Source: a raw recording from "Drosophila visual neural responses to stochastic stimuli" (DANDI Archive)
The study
The authors altered ion channel expression in single cell types of the fruit fly motion-detection circuit, to ask how the timing of excitatory and inhibitory inputs bears on the speed tuning of the direction-selective cells T4 (light edges) and T5 (dark edges). Tm3 is an excitatory medulla input to T4.

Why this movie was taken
It is one of many recordings collected to measure the responses of individual cell types to visual stimuli, with and without manipulation; the collection also has control and cacophony-RNAi Tm3 flies. This living female fly has RNAi against the potassium channel slowpoke in Tm3. One two-photon panel (930 nm) shows Tm3 neurons in the optic lobe with the voltage indicator ArcLight, which dims slightly on depolarisation. The stimulus during the clip is not stored, and scale is not recorded. The clip is an excerpt (raw frames 3781-4560 of 10060), 4 averaged per frame: 195 frames, 0 to 59.69 s at the stated 13 Hz (a series header says 3 Hz, taken as an error). Frames appear already motion-corrected, so black margins or jumps may occur; 1 px smoothing, fixed contrast, no bleaching correction, 2x enlargement, possibly rotated or mirrored. Voltage signals may be too small to see; horizontal stripes or uniform flicker are probably stray stimulus light.

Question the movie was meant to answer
How does Tm3 membrane voltage, reported by ArcLight, vary over time during visual stimulation when slowpoke is targeted?

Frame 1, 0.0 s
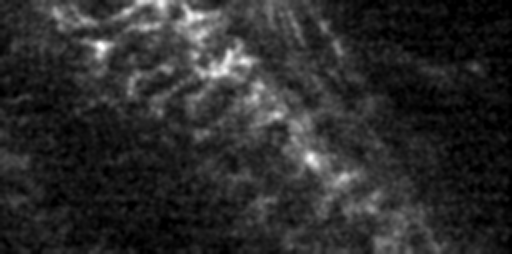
Tm3 neurons relay light increments through the fly's medulla, and here their ArcLight-labelled membranes form a diagonal band of branched, knotted neurites with thinner, roughly parallel fibres running off one side. The band is probably one layer of arbors from many neighbouring columns, and the fibres are probably neurites passing between layers; the frame alone cannot say which layer this is. From other work, photoreceptors drive L1, whose glutamatergic output is sign-inverting, so Tm3 depolarises when light increases. Tm3 then excites T4 dendrites in medulla layer 10, where its timing relative to other inputs helps set speed tuning.

Slowpoke is a calcium-activated potassium channel that normally helps repolarise membranes. Knocking it down in Tm3 might therefore enlarge, prolong or reshape its graded responses, though other channels could compensate.

The brightest knots probably reflect dense or strongly expressing membrane in focus rather than hyperpolarised cells, because resting ArcLight brightness depends on both expression and voltage. This frame is thus an anatomical baseline with unknown membrane potential. Depolarisation would appear as slight dimming of the arbors, and with each frame spanning about 0.3 s, brief responses would be blunted.

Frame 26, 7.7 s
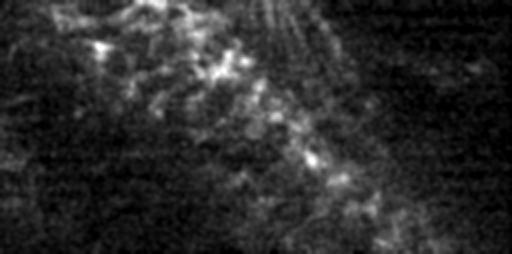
The fly's visual stimulus seems to alternate between two states, and the Tm3 arbors may register the switch. From about 1.0 to 6.2 s the light reaching unlabelled tissue jumps up and down in broad bands from frame to frame, as a flickering screen would make it; from 6.2 s it settles into fine, regular striping, as a steadily lit screen would. Just after the settling, the bright knot farther along the band and the arbors around it are about 6% dimmer than in the 1.5 s before, while the branched knot is unchanged and the arbors at the other end of the band brighten. Dimmer ArcLight would mean depolarisation in that part of the Tm3 population, but one transition cannot separate a local response from a slight tilt of the brain.

The finer neurites also look different: some links between knots fade, and a faint rounded profile appears beside the band at 7.7 s. Differences of this size arise between any two neighbouring frames, so counting noise in a dim 0.3 s image is explanation enough. Nothing here yet shows what slowpoke knockdown does to Tm3.

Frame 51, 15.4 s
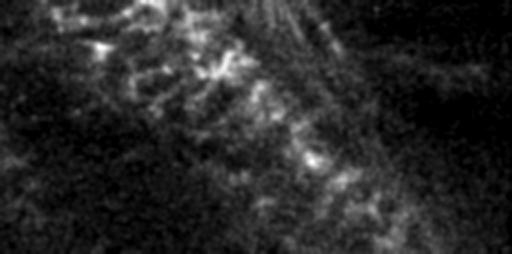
The light on the fly stays steady until about 11 s and then flickers again, and part of the Tm3 population follows the switch. The bright knot farther along the band becomes about 4% brighter over the first 2 s of flicker, and the arbors around it about 3%, after subtracting the light seen in unlabelled tissue. Brighter ArcLight means a more negative membrane, so these cells are probably a little less depolarised under flicker than under steady light. A small movement linked to the stimulus could do the same, and the branched knot hardly changes.

The surroundings darken sharply at 15.4 s, in a horizontal zone that crosses the field on both sides of the band. That is one dark moment of the flicker caught partway through the scan, and not Tm3 voltage.

The parallel fibres can be followed farther at 8.9 s and then look shorter, one mid-band knot sharpens at 12.9 s and softens by 14.2 s, and the rounded profile is gone by 8.9 s. Such changes rarely carry over to the next frame, so they probably reflect noise in thin, dim membrane more than brain movement.

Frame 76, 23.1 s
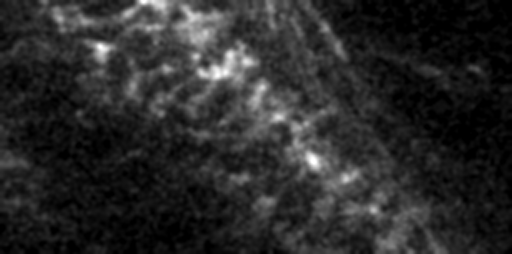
Part of the Tm3 population dims again as the flicker stops, which makes a real response likelier. Broad light fluctuations end at about 16.2 s, fine striping fills the field to about 21 s, and flicker then returns. At the 16.2 s switch the bright knot farther along the band loses about 10% and the arbors along and beyond it about 4% of their light over 0.9 s, while the branched knot changes by less than 1%; when flicker resumes, that stretch of arbors regains about 4%. The timing and direction match the previous switch. They fit Tm3 depolarising when the light turns steady and then drifting back, though a stimulus-linked movement of the brain remains possible.

Because the medulla is retinotopic, a response confined to part of the band could mean that only those columns look at the screen, or that the band cuts through different Tm3 layers. No dimming is seen travelling along it, but 0.3 s frames would blur one.

The lobe beside the branched knot stands out more from 16.6 to 19.1 s, and a mid-band arbor blurs at 21.8 s and re-forms by 23.1 s; these are within the noise of single frames. A switch of this kind says nothing on slowpoke without control flies.

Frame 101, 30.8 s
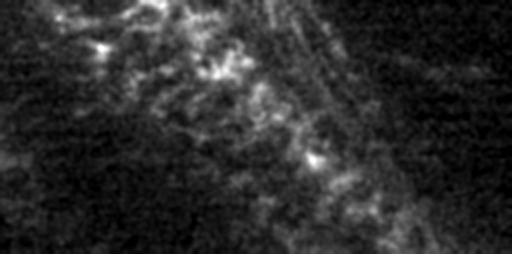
The Tm3 arbors dim once more when flicker gives way to steady light, at about 26 s, and this time more of the band joins in. Over the next 0.9 s the branched knot loses about 6%, the arbors along and beyond the bright knot about 6%, and the bright knot itself about 9%, with light from unlabelled tissue already subtracted, so loss of stray light does not explain it. This is the third such switch and the third dimming of the same stretch, as expected if Tm3 depolarises when the light steadies. The part of the band at the other end again does not dim, which a uniform response would have made it do, so a stimulus-linked tilt of the brain cannot be ruled out.

The mid-band arbor softens at 24.3 s, sharpens at 25.5 s, and looks like a small loop at 30.8 s. The loop is absent 0.3 s earlier, so it is probably noise in dim membrane rather than branches curving round an unlabelled space.

Regular striping lasts from about 26 s to 31 s across labelled and unlabelled tissue, marking the steady stretch. Slowpoke's effect on Tm3 remains untested here.

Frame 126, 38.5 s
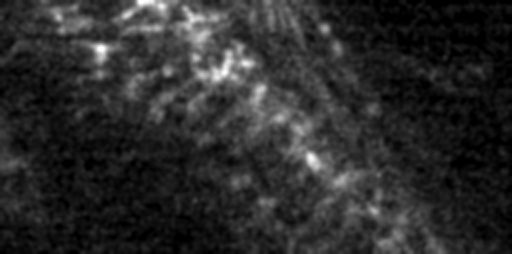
The Tm3 arbors pass through another full stimulus cycle and dim at its end as before. Unlabelled tissue flickers from about 31 s to 36.2 s and then turns steady. Over the following 0.9 s the branched knot loses about 4%, the bright knot about 9% and the arbors along and beyond it about 6%, and that stretch is still near the low end of its range at 38.5 s. A fourth repeat at a switch makes chance an unlikely cause. The fall comes within one 0.3 s frame, whereas recovery takes seconds, as a transient depolarisation followed by slow return could give. That slow return could reflect the cells, their inputs or adaptation, and cannot be credited to missing slowpoke current.

The rise in background at 34.5 s and its fall by 36.0 s belong to the flicker. They add light to the detector whether or not Tm3 responds.

The mid-band arbor is a short rod at 32.0 s, broad around 34.5 to 36.0 s and compact by 38.5 s; these outlines change from frame to frame and carry no evidence of remodelling.

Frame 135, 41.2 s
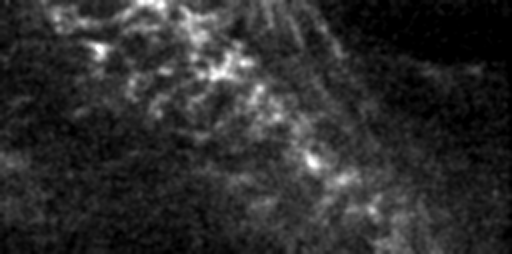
The Tm3 arbors sit through the end of a steady stretch and meet renewed flicker in the last frame. Striping is regular through 40.9 s and breaks up at 41.2 s, when the light across the field becomes uneven. The near-black area beyond the parallel fibres at 41.2 s is one dark moment of the screen, because the same height of the image darkens across the field while tissue scanned at other heights is brighter than usual. Its edge is therefore a moment in time during the scan and says nothing about where the neuropil ends.

The arbors do not brighten or dim clearly at this switch: taken together they stand close to their average at 41.2 s. Tm3 would be expected to hyperpolarise when its patch of screen darkens, but a frame averages four brief scans, so a response to one dark moment would be diluted.

Short side branches below the branched knot swell into a rounded profile at 40.0 s, look like oblique strands at 40.3 s and are beaded at 41.2 s. The crisp look at 41.2 s may owe something to the darker background, and such quick reversals are within single-frame noise.

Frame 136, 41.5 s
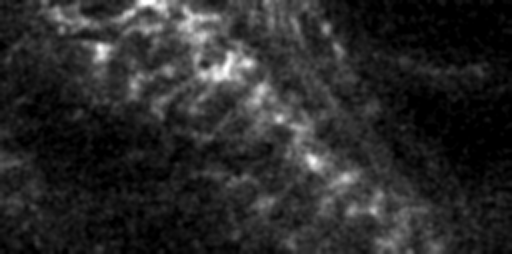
The Tm3 arbors show no voltage change that can be read over this single 0.3 s step. Their summed brightness is the same within 1%, and the small differences between knots are no larger than those between other neighbouring frames.

The screen has not simply stayed dark. Regular striping is absent, but the darkest zone is now at the middle height of the field, where a moment ago the upper part was darkest, so the light is fluctuating faster than the frames. Each Tm3 column would then receive increments and decrements within one frame, and its brief depolarisations and hyperpolarisations would largely cancel in the average.

The side branches below the branched knot look beaded at 41.2 s, and some now join into a longer oblique strand reaching toward the knot. Neurites cannot grow or fuse this fast, so the beads were probably noise along a continuous dim branch rather than varicosities. Slowpoke's effect remains unreadable.

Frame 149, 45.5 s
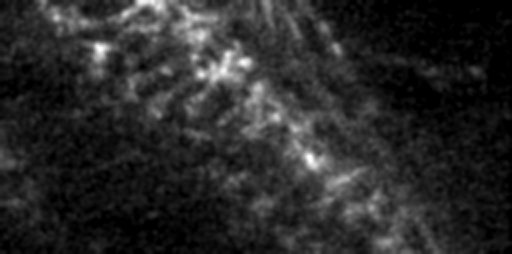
The Tm3 arbors are under flicker throughout these 4 s and show one sharp swing that fits their preference for light. At 42.8 s the unlabelled tissue is dark and the arbors are about 4% above their average; 0.3 s later the screen light rises and the arbors fall to about 4% below it. Hyperpolarisation in the dark and depolarisation on a light increment would move ArcLight this way, and added stray light would have moved it the other way. I would not lean on it, since in the other frames of this stretch arbor brightness does not follow the light so clearly, and single frames are noisy.

The stretch around and beyond the bright knot ends the interval about 6% above its average, so it is less depolarised, or better in focus, than usual.

The thin neurite below the branched knot is lost by 42.2 s, and a strand at the underside of the knot shows at 42.8 and 44.9 s and weakens by 45.5 s. Its return along a similar path supports a real side branch near the limit of detection. Slowpoke's effect on Tm3 remains unresolved.

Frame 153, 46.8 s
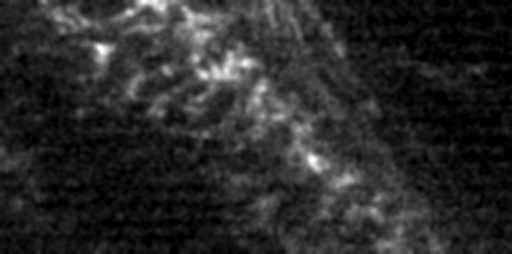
The flicker stops and the Tm3 arbors dim together, the clearest response-like change so far. The light turns steady at 46.2 s after a dim moment at 45.2 to 45.8 s, so many columns probably see an increment. At 46.2 s the arbors as a whole stand about 6% below their average, among the lowest values yet, and partly recover to about 4% below by 46.8 s. Over these three frames the branched knot loses about 7% and the bright knot and its neighbours 5 to 6% compared with the late flicker, although stray light in unlabelled tissue rises. Depolarisation of Tm3 on a light increment would dim ArcLight in just this way.

The same dimming followed the earlier switches from flicker to steady light, at about 6, 16, 26 and 36 s, in the stretch around and beyond the bright knot. Random frame-to-frame noise would not keep that timing. Movement coupled to the stimulus is the main rival, since on the earlier switches the dimming was uneven along the band; a loss of focus is less likely, as the bright knot dims at these switches without becoming wider.

The sharp fall and slower return look like a transient response with a tail. Whether slowpoke knockdown lengthens that tail needs control flies.

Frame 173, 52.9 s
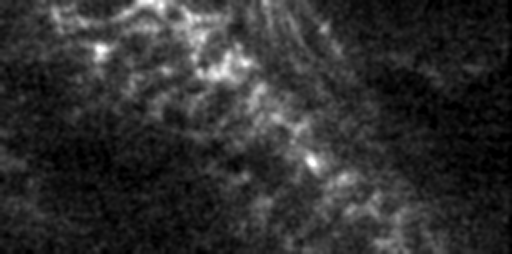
The Tm3 arbors recover from the dip, and flicker then begins again. The arbors as a whole are back near their average brightness by 47.7 to 48.3 s, about 2 s after the light steadied, so any depolarisation was transient and did not settle into a lasting shift large enough to see. A slow return could reflect slowpoke loss, ordinary Tm3 adaptation or a change in the upstream L1 drive, and this fly alone cannot tell them apart.

Striping stays regular until about 51 s and then breaks into uneven light, marking the new flicker. The haze that fills the gaps between arbors at 52.0 to 52.9 s is mostly this: unlabelled tissue at the same heights in the field brightens too, in zones that shift from frame to frame. It lowers the contrast of the side branches and of the lobe beside the branched knot without any change in their membrane.

Under the flicker the stretch around and beyond the bright knot is again brighter, about 4% above its average at 52.9 s, on the hyperpolarised side of its range. No large, lasting shift follows.

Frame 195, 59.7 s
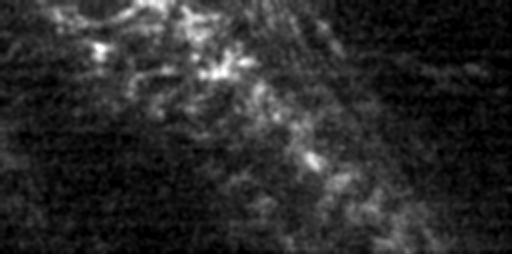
The Tm3 arbors meet a sixth switch from flicker to steady light, at about 56.2 s, and dim again in the same place. The bright knot loses about 5% and the arbors along and beyond it about 4% over 0.9 s, while the whole band falls only about 2%. Six dimmings at six switches, 10 s apart, are hard to explain by noise. Transient Tm3 depolarisation when the light steadies is the simplest reading for those columns, with stimulus-linked brain movement as the rival.

ArcLight has barely bleached: the arbors together are about as bright in the last 10 s as in the first, so no large, lasting shift in potential is apparent either, although a steady offset caused by slowpoke loss would not show in one fly.

Striping returns with the steady light at about 56 s and lasts to the end. A forked arbor above the bright knot becomes a diffuse patch by 54.2 s, the lobe beside the branched knot separates at 55.1 s, rejoins by 58.5 s and stands apart at 59.7 s, and a hooked neurite sharpens. These changes are within single-frame noise and small shifts. Any slowpoke effect needs stimulus-aligned averaging in many flies with controls.

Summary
Tm3 neurons carry light-increment signals through the medulla to T4. From other work, L1 drives them through a sign-inverting synapse, so increments depolarise Tm3, which would dim ArcLight; Tm3 is probably cholinergic and excites T4 (PMC5435463). Slowpoke normally passes a repolarising potassium current, so its knockdown might enlarge or prolong these responses.

Stray light in unlabelled tissue reveals the stimulus rhythm: about 5 s of irregular flicker (roughly 1-6, 11-16, 21-26, 31-36, 41-46 and 51-56 s) alternating with 5 s of steady light, seen as regular striping. Each time flicker ends, the arbors around and beyond the bright knot dim by 4-6% within 0.9 s and recover over about 2-4 s. They brighten by about 3% when flicker returns. The branched knot joins clearly at three of the six switches, and the arbors at the opposite end of the band mostly do not. Overall brightness is nearly the same at the end as at the start, so bleaching is slight.

Finer branches seem to fade and return, but neighbouring frames differ almost as much as frames 10 s apart, so most of this is noise in dim membrane.

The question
The movie gives a partial answer after measurement, though hardly by eye. ArcLight in part of the Tm3 population varies with the stimulus: it dims when flicker gives way to steady light, as a transient depolarisation would, most visibly at 46.2 s. Six repeats make chance unlikely, but do not exclude a stimulus-linked movement of the brain, because the dimming is uneven along the band. The near-black area at 41.2 s is a dark moment of the flicker, not a tissue boundary.

A control fly, another slowpoke-RNAi fly and a cacophony-RNAi fly show the same 10 s rhythm and dim on average when flicker ends, with more scatter, so the dip itself is not a sign of slowpoke loss. Its size or tail might be, but the stored clip lacks the stimulus sequence and a handful of flies cannot show it. Responses to single flicker steps are too brief for 0.3 s frames.

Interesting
1. The dimming at flicker offset is local, strongest around and beyond the bright knot. Those columns may face the screen, or the band may include Tm3 arbors in different layers; a slight stimulus-linked tilt could also do it. I am fairly confident that it is stimulus-locked and unsure that it is voltage. A voltage-insensitive membrane marker imaged under the same stimulus would decide.

2. A faint strand beyond the parallel fibres persists through the movie. It could be a Tm3 cell-body fibre, another labelled neuron, or autofluorescent tissue. I am unsure. Tracing it in a stack, with a neuropil stain and an unlabelled fly, would decide.

3. The fall at flicker offset takes one frame, whereas recovery takes seconds. Missing slowpoke current, ordinary adaptation of Tm3 or its inputs, or averaging over columns could set that tail. I am unsure. Faster imaging of the same switch in control and knockdown flies would show whether the tail lengthens.

